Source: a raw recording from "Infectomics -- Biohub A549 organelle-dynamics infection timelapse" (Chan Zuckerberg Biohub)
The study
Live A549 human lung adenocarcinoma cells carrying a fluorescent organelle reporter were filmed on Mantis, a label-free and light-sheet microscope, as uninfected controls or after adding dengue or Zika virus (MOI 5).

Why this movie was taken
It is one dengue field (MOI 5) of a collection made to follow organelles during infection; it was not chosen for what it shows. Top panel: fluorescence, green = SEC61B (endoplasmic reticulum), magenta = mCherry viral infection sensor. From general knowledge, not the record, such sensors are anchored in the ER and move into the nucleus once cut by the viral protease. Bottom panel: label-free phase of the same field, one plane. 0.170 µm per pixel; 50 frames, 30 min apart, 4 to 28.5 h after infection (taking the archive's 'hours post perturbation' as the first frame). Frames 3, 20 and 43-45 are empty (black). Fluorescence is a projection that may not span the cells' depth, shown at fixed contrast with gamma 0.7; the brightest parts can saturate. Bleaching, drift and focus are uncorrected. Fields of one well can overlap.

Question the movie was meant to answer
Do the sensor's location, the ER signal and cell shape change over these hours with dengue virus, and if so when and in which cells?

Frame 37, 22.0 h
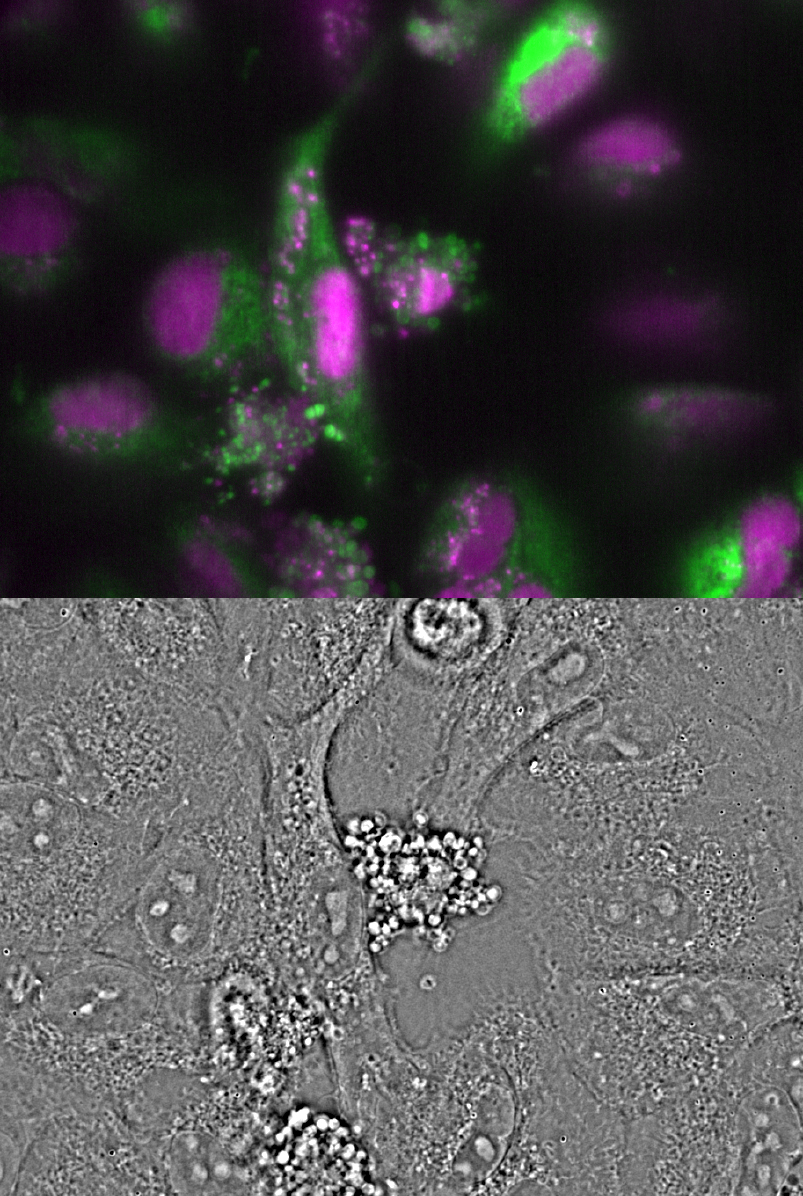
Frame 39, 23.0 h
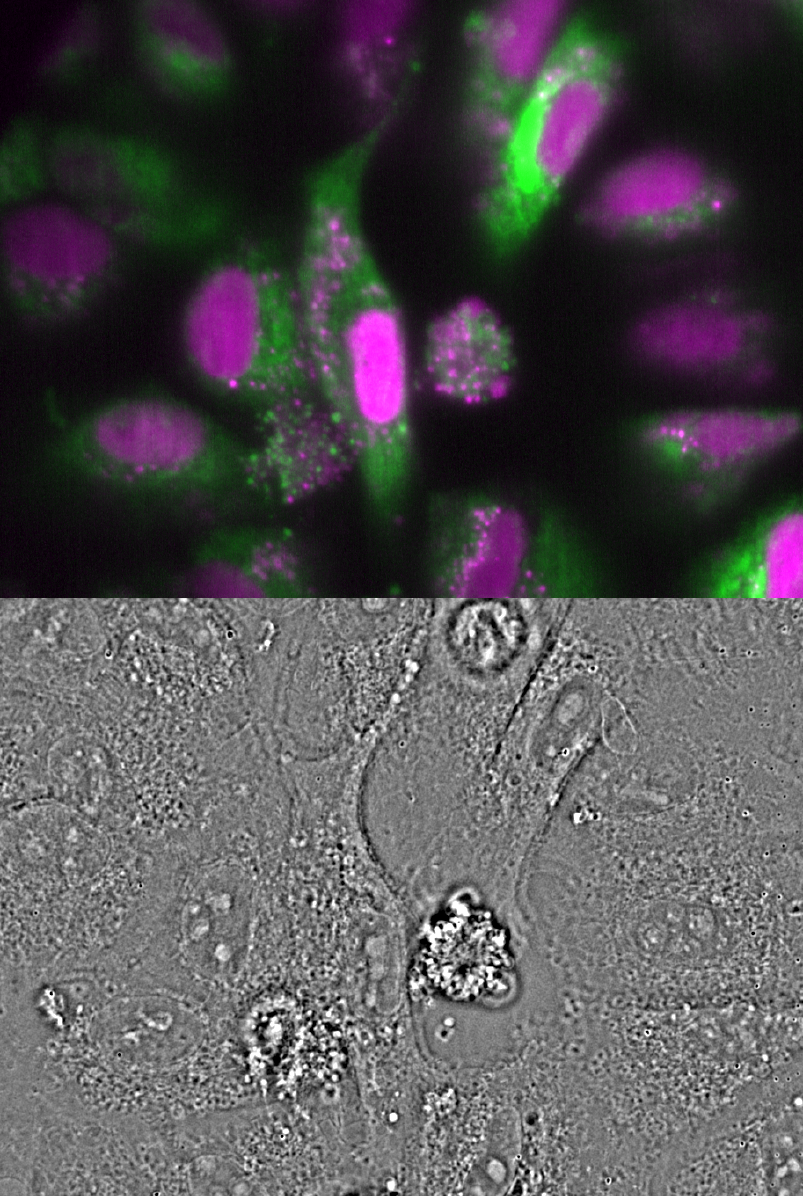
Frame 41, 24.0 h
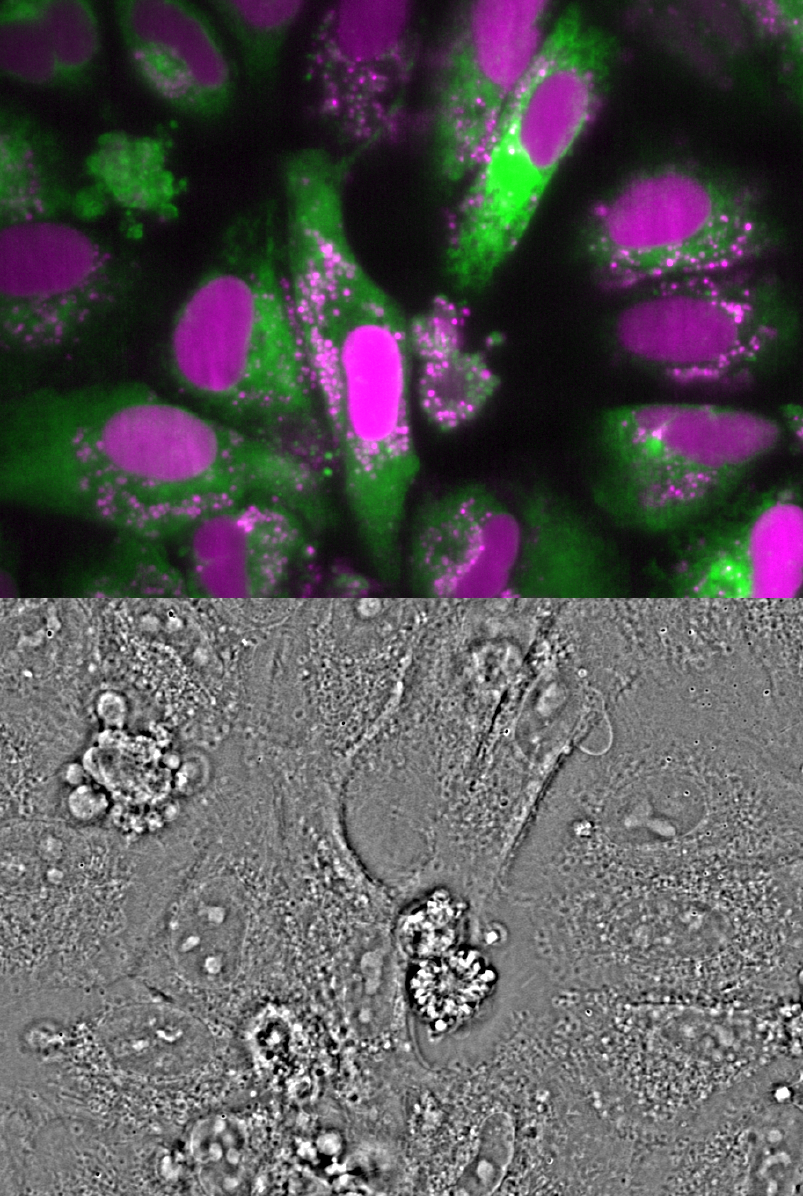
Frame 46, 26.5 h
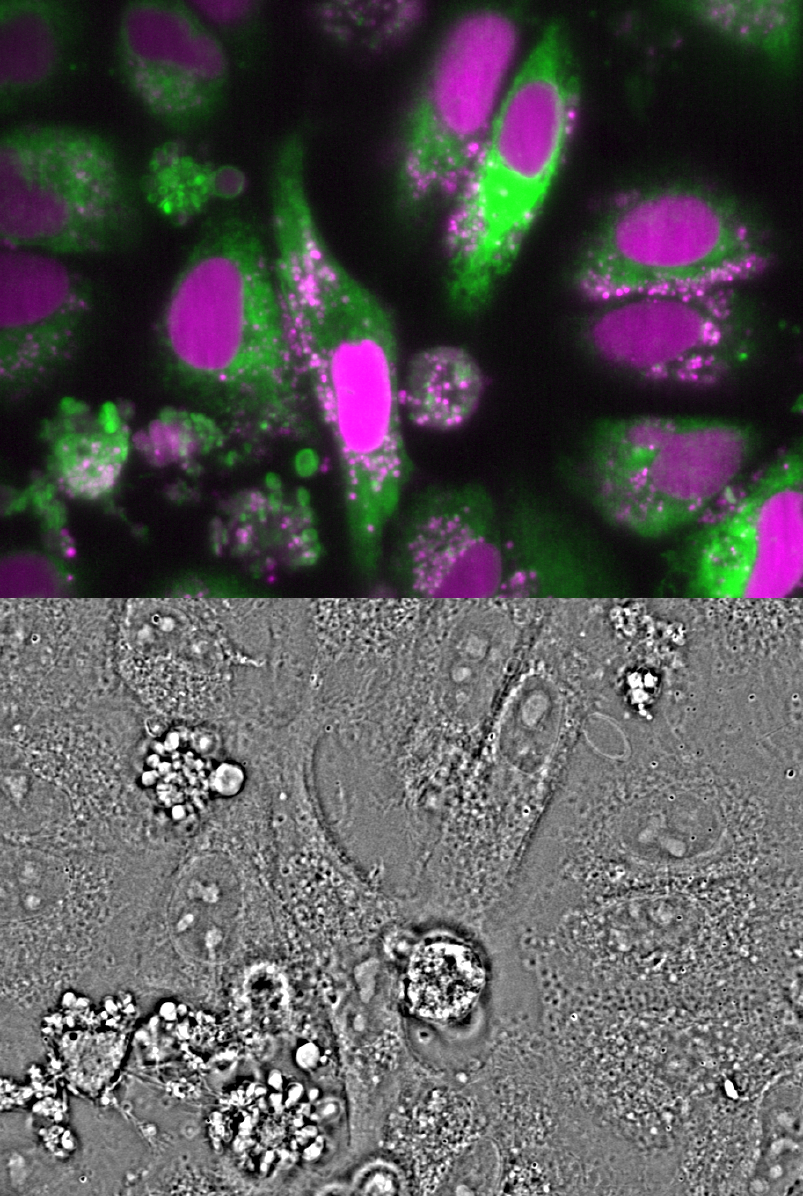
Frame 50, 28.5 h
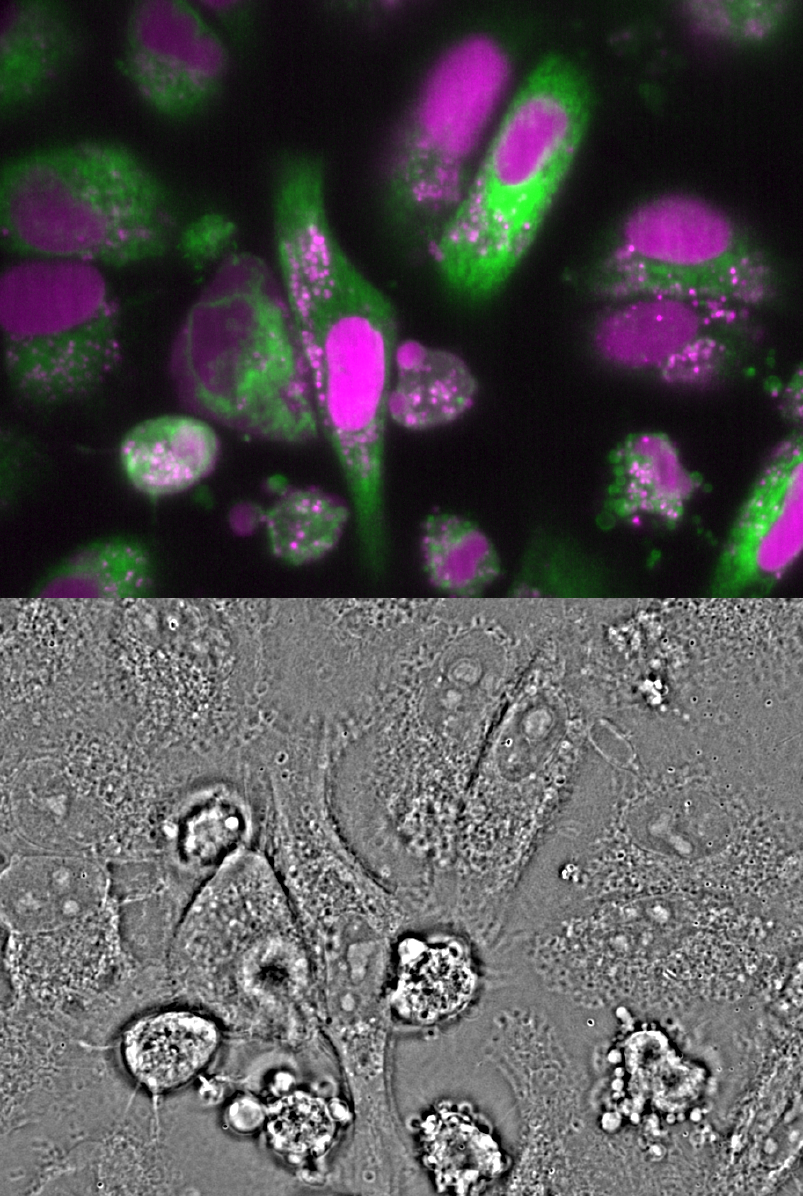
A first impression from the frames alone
Nuclear-to-cytoplasmic mCherry contrast seems to fall an hour or more before this cell collapses. Seen: at 24 h the nucleus is distinct. At 26.5 to 27.5 h it looks hazy and dull against a more mCherry-filled cytoplasm, while neighbouring nuclei in the same frames stay crisp and bright, so field-wide focus is a poor explanation. The cell is still flat at 27.5 h and blebbing at 28 h. Inference: the nuclear permeability barrier or import may weaken before contraction. That would make it a possible second example of what the newcomer's left neighbour shows at 28.5 h. ER moving over the nucleus or local defocus could also lower the contrast, and the dense nuclear remnant at 28.5 h does not fit complete leakage.

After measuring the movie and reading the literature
Hazier nucleus before death, cause not settled
In one dengue-exposed cell the red nucleus stood out about a third less in the last two hours before the cell collapsed, but the nucleus kept its red signal and the same cell had shown equally low contrast seven hours earlier, so a leaking nucleus is not shown and a change of focus or cell shape remains the likelier, unproven, cause.

The decisive test, a raw z-stack, cannot be run here, and one check came out against a pure focus explanation; both limit what follows.

One dengue-exposed cell lies flat until 27.5 h and is blebbing at 28.0 h. In the three frames available before collapse, its nuclear-to-cytoplasmic mCherry ratio is about 30% below its value at 24-24.5 h: 6.5-7.0, then 4.7, 5.1, 4.2 with puncta masked. So the first reader saw something measurable. Nearly all of it is a rise in cytoplasmic red; nuclear red falls by 1-12% and is higher again during collapse.

In part the haze is two-coloured and comes and goes. The ER-dark nucleus fills in at 26.5 and 27.5 h, is clearer between, and at 28.0 h, with collapse under way, is sharp and ER-rimmed. That points to changing depth of the cell in the projection. But at 27.0 h ER contrast and red edge match 24-24.5 h, and the ratio is still about 24% lower, so defocus alone does not account for it. Crowded puncta or a thickening cell could.

The cell's own history is the best control: in four of four well-contrasted frames at 19.5-21 h the ratio was 3.5-3.9, lower than any of the three pre-collapse values, and it recovered to 7.0 and lived seven hours more. A low ratio therefore does not by itself mark imminent death. Three usable neighbours in the same frames were steady; a fourth that seemed to fall had its cytoplasm sampled on another cell and is withdrawn.

Across six other dying cells (four in two other fields of this well, two in this movie), all six end below their first two well-focused frames, by about 10 to 80%. This favours some pre-collapse change and weakens my earlier reading. It is not clean: two lose focus together with the ratio, two had dipped and rebounded, two change little, and one of three usable survivors falls too. Windows were chosen after seeing the data, and all cells come from one well.

The measure does detect real leakage: the left neighbour drops from 0.50 to 0.13 in nuclear red in one interval, matching its periphery. That swollen, abrupt event differs from this blebbing collapse.

Projection of a limited depth could have produced the whole effect. The closest papers opened report nuclear leakiness early in apoptosis and nucleoporin loss in dengue; no paper accompanies the record. Seen: a one-third fall in one cell. Untested: its cause. I favour imaging geometry (60%), then shape change (25%), with barrier or import weakening at about 12%.

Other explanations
(a) Real pre-collapse change of cell shape: thickening or puncta redistribution before retraction, about 25%. For: 6 of 6 other dying cells end below their first sampled frames, and it fits frame 47. Against: 1 of 3 usable survivors also falls; sampling of cells and windows was post hoc. Not cleanly separable from the geometry explanation.
(b) Partial weakening of import or permeability barrier, about 12%. For: cytoplasmic red rises about 30-40% while nuclear red falls by 1-12%; 6 of 6 dying cells lower. Against: equal or higher cytoplasmic red in the same cell at frames 28-29 and 32-35 (0.089-0.111) without death for 7 h; nuclear red retained through collapse. Mechanism untested.
(c) ER over the nucleus, about 3%: explains the green fill-in at 46 and 48, not the red rise at 47.
(d) Field-wide focus or bleaching alone: unlikely, since 3 of 3 usable same-frame neighbours are steady, though focus is not uniform across the field.
(e) A second example of the left neighbour: unlikely. That cell is at 7.35 (from about 8) at frame 49, then loses three quarters of nuclear red in one interval, swollen rather than blebbed.

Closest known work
Nearest: PMC7184752 (opened at passages), a review: nuclear leakiness can precede caspase activation in apoptosis, and ruptured nuclear bubbles can release nuclear proteins. Same idea; not dengue-specific, not this sensor. PMC7354628 (opened at passages): dengue in Huh-7 reduces Nup153, Nup98 and Nup62 at 24 h, with evidence for NS2B3; fixed/bulk assays, not live timing before death. PMC9640912 (opened at passages): FlavER, same sensor principle, nuclear translocation from about 8 h in live dengue; passages read do not describe nuclear loss before death. Others seen only as search hits. What would be new, if real, is only the live timing of a partial fall before collapse in dengue-exposed cells; it is not established here.

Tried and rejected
A check segmentation merged nuclei with puncta; a check crashed; a check printed no numbers, rerun as 29-30. The plain ring of a check includes puncta and, at frames 46-48, part of the target's nuclear lobe; checks mask puncta and use ER-bright pixels.
Changed after rechecking: I dropped N_mid as a surviving cell that falls (ROI on the next cell); dropped the claim that three other dying cells show no sustained fall; lowered focus/geometry from 80% to 60%; and stopped comparing with frames 24-27, which were blurred field-wide (26-27) or puncta-contaminated.
A check, puncta-masked N/C to last flat frame: A 4.00, 6.22, 6.51, 5.71, 4.16 (frames 40-43, 45; baseline taken as 41-42 because frame 40 was blurred; by frames 40-41 it is 4.0 and 6.2); B 14.1, 14.0, 16.0, 7.9, 10.1, 10.4; C 11.8, 12.1, 6.8, 6.9, 9.5, 9.0; D 15.1, 14.7, 8.4, 6.9, 4.7, 2.7 (green ratio 0.07 to 0.58); DY2 10.7, 11.1, 9.2; LEFT 8.15, 8.40, 7.94, 7.35 (41, 46, 48, 49). A's and C's rings touch neighbouring material, so they are weak. The older puncta-included measure gave no consistent fall for A (3.62 to 3.68), B or C.

